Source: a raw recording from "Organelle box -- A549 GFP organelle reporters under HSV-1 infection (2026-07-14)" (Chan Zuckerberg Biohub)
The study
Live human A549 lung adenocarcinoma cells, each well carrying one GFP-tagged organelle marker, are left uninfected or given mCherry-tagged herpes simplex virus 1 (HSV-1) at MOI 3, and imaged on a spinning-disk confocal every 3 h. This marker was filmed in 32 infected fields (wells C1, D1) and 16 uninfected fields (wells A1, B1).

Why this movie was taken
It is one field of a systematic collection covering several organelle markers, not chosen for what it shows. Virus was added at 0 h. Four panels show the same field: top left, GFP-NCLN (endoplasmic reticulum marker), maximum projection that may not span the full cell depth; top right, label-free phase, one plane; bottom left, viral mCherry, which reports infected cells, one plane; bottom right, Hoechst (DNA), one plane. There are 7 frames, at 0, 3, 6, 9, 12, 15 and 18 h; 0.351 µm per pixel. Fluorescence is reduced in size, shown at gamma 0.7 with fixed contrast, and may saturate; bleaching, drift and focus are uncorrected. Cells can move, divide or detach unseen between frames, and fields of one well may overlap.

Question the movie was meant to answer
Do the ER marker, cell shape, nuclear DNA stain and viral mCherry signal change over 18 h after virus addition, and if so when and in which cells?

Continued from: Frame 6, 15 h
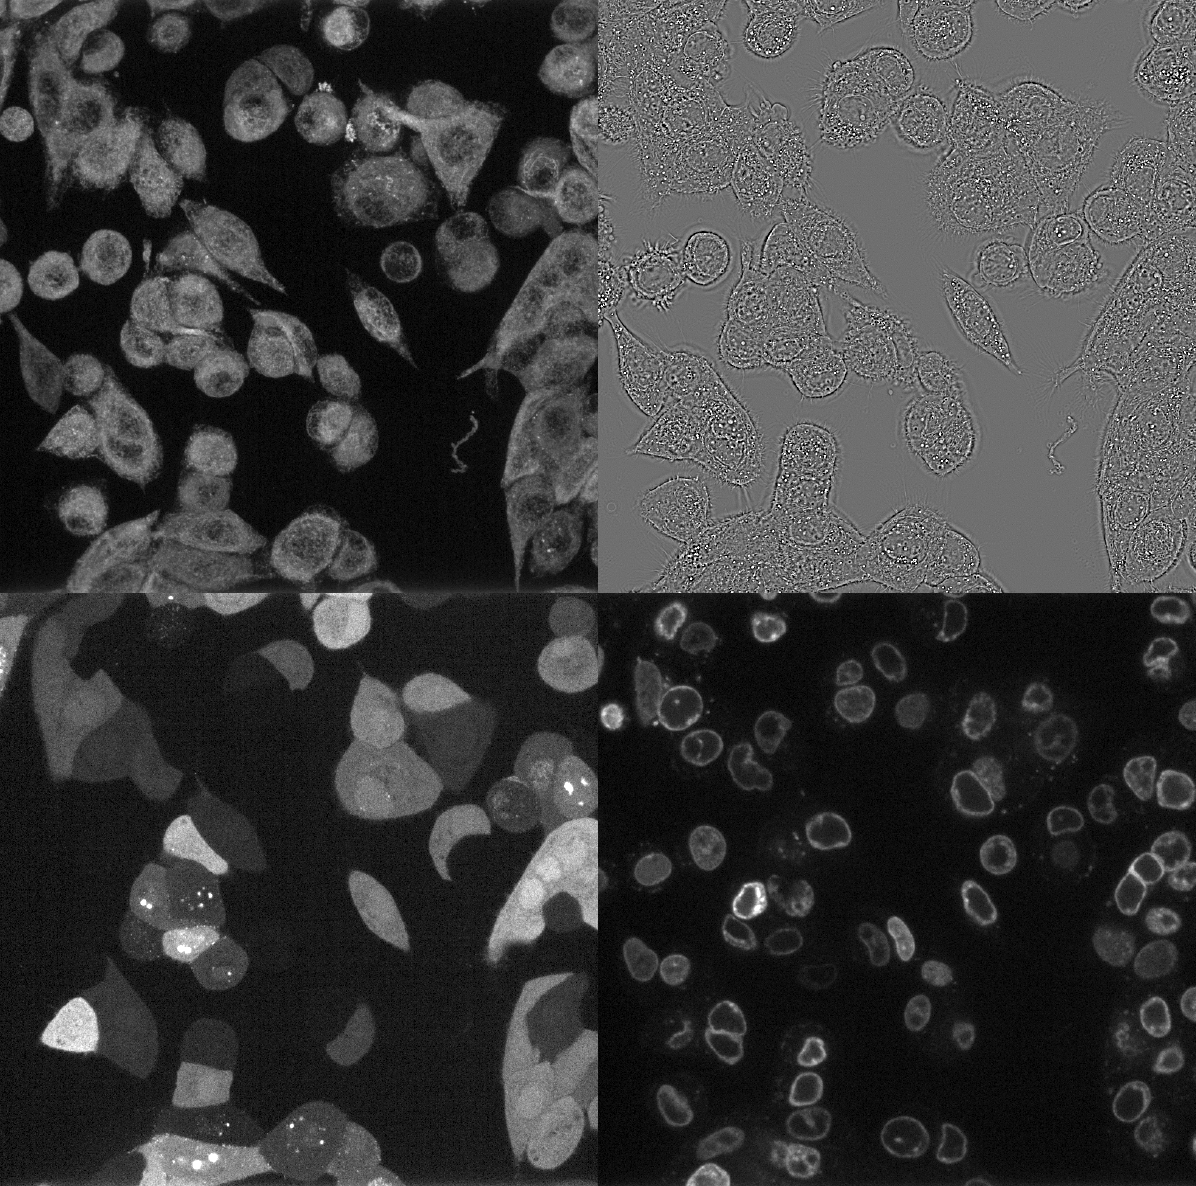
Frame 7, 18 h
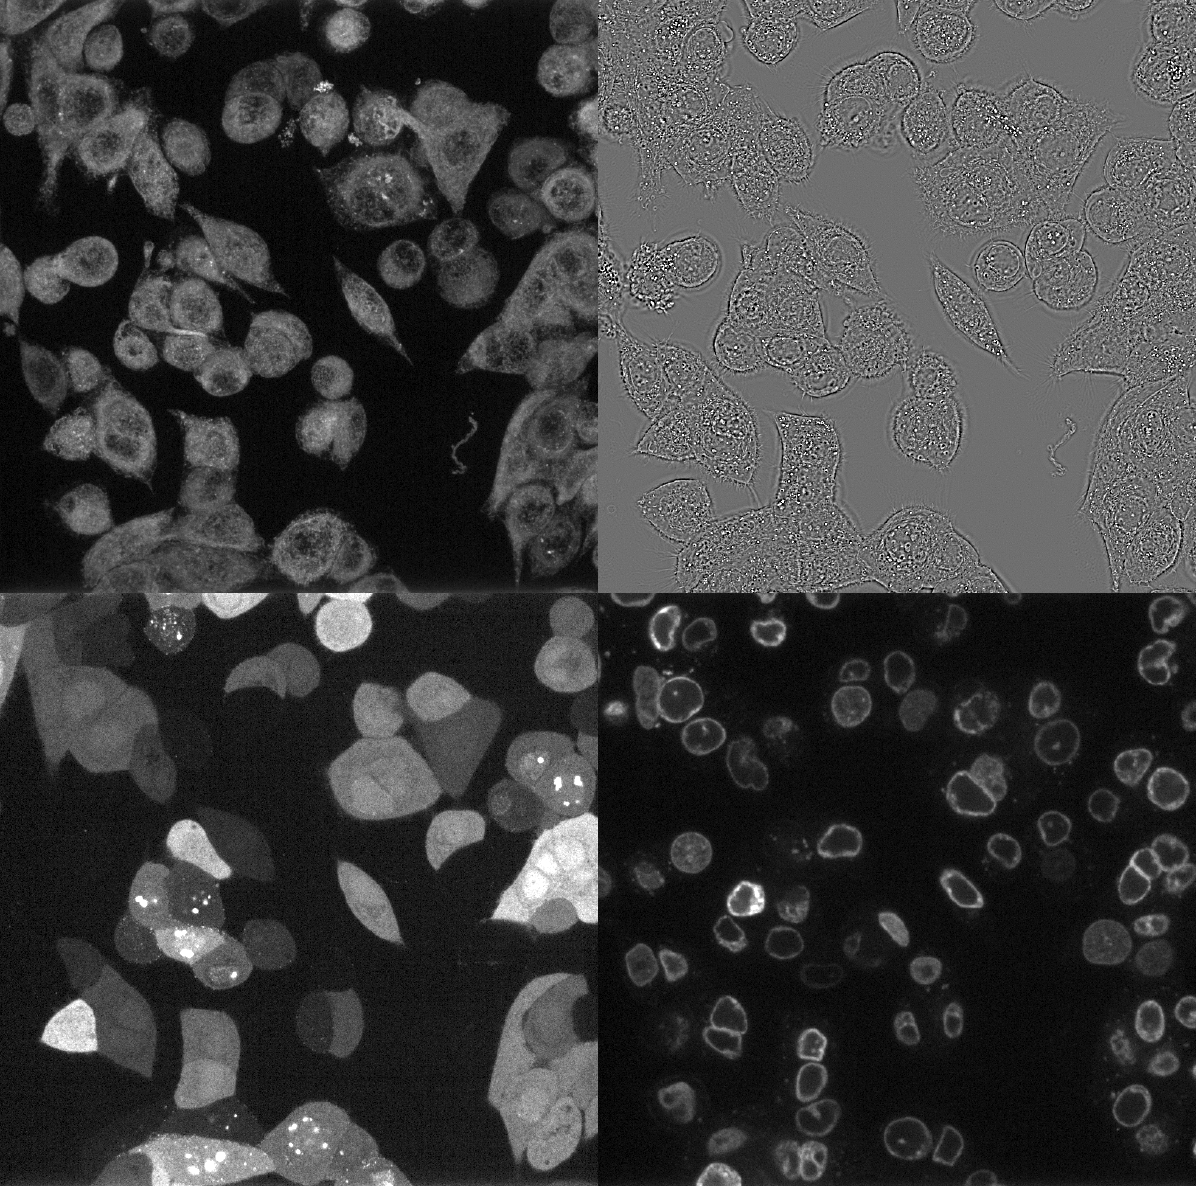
Infected cells are now well into late infection, with reporter over about three-quarters of nuclei, and the laggards are catching up. The upper cell of a stacked pair has climbed from about a seventh to roughly two-thirds of its partner's mCherry level, and several previously dark round cells are faintly positive. One top-edge cell went from faint specks to many bright foci, and large foci have grown in clustered nuclei, probably as replication or assembly sites expand. In the large cell with nicalin puncta, small foci have instead given way to diffuse signal, so foci may be transient there, unless they left the plane.

Rim-bound chromatin now marks about 80% of mCherry-positive nuclei, whereas most negative nuclei keep evenly textured DNA, which strengthens the link to infection. One small cell, compact and round since 3 h, has a sharply rim-bound nucleus with no visible mCherry, so reporter probably misses some infected cells.

The stacked cell re-spread from a dome (roughly 230 to 330 µm²) as its reporter rose, so rounding is not necessarily terminal. Nicalin puncta have brightened beside the nucleus in the large punctate cell, but most ER stays fine. The blebbing negative cell is more ragged, with faint DNA, probably dying, yet most infected cells remain intact and attached at 18 h.

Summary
HSV-1 takes over A549 nuclei in order to copy its DNA and make its proteins, while the ER supplies membrane proteins. At 0 h the cells form joined islands with fine, nicalin-marked ER, textured nuclei and no mCherry. By 3 h cells begin to retract and separate, and by 6 h many have rounded, mostly without detectable reporter; cover falls from about 73% to 48% by 12 h and then holds. Faint mCherry appears in about eight cells at 6 h, reaches more than twenty at 9 h, and covers about three-quarters of nuclei by 18 h, with large differences between neighbours. Some cells hold mCherry diffusely, while others build nuclear foci, possibly replication or assembly sites, or aggregated tag. Chromatin shifts to the nuclear rim in a few cells at 6 h and clearly by 9 h, as known when replication compartments expand (PMC6832731), and this is widespread by 15–18 h. The ER mostly stays finely textured, with transient or local puncta, but the nicalin signal falls. No clear mitotic figure appears. A few cells look dying, but most remain attached.

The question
Largely answered. The mCherry result is clear: absent at 0–3 h, first seen at 6 h, widespread by 9 h and still rising at 18 h, though unevenly. Nuclear DNA becomes rim-bound, in 80% of positive nuclei and about 30% of negative ones at 18 h; uninfected fields stay near 5%. Cell shape changes early (3–6 h), before most cells show reporter, and matches its level poorly. Three uninfected fields instead spread and gained nuclei, with mitotic figures, so the contraction goes with infection, although wells also differ. The ER keeps its fine texture and its puncta do not track mCherry. Total nicalin signal fell to about a third by 18 h while uninfected fields ended near their starting totals, so bleaching alone does not explain it. HSV-1's degradation of host mRNA (PMC7925104) may contribute, as may the loss of cells, or of tall rounded cells' upper parts from the projection.

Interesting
1. Chromatin displacement does not scale with reporter here. The dim polygonal cell beside the brightest early cell has a rim-bound nucleus by 9 h and stays weakly positive to 18 h, and one small cell, round since 3 h, has a rim-bound nucleus without visible mCherry. Among positive nuclei in this field the two are barely correlated, although in a field from well D1 they are. Replication compartments may form while late expression is restricted. Fairly sure of the pattern here, unsure of the cause. Test: stain ICP4, ICP8 and a late protein, with and without a viral polymerase inhibitor.

2. Diffuse and focal mCherry occur in different cells, and foci grow in clustered nuclei yet fade in the large punctate cell. They could mark different stages, different amounts of assembling capsid, or aggregation of the tagged protein. Sure of the two patterns, less of the fading, which focus could mimic. Test: z-stacks at shorter intervals with replication and capsid markers.

3. Rounding can partly reverse: the upper stacked cell re-spread between 15 and 18 h as mCherry rose. Contraction may be a regulated, temporary response. Fairly sure of the event, but it is one cell. Test: track many infected and uninfected cells while inhibiting ROCK.

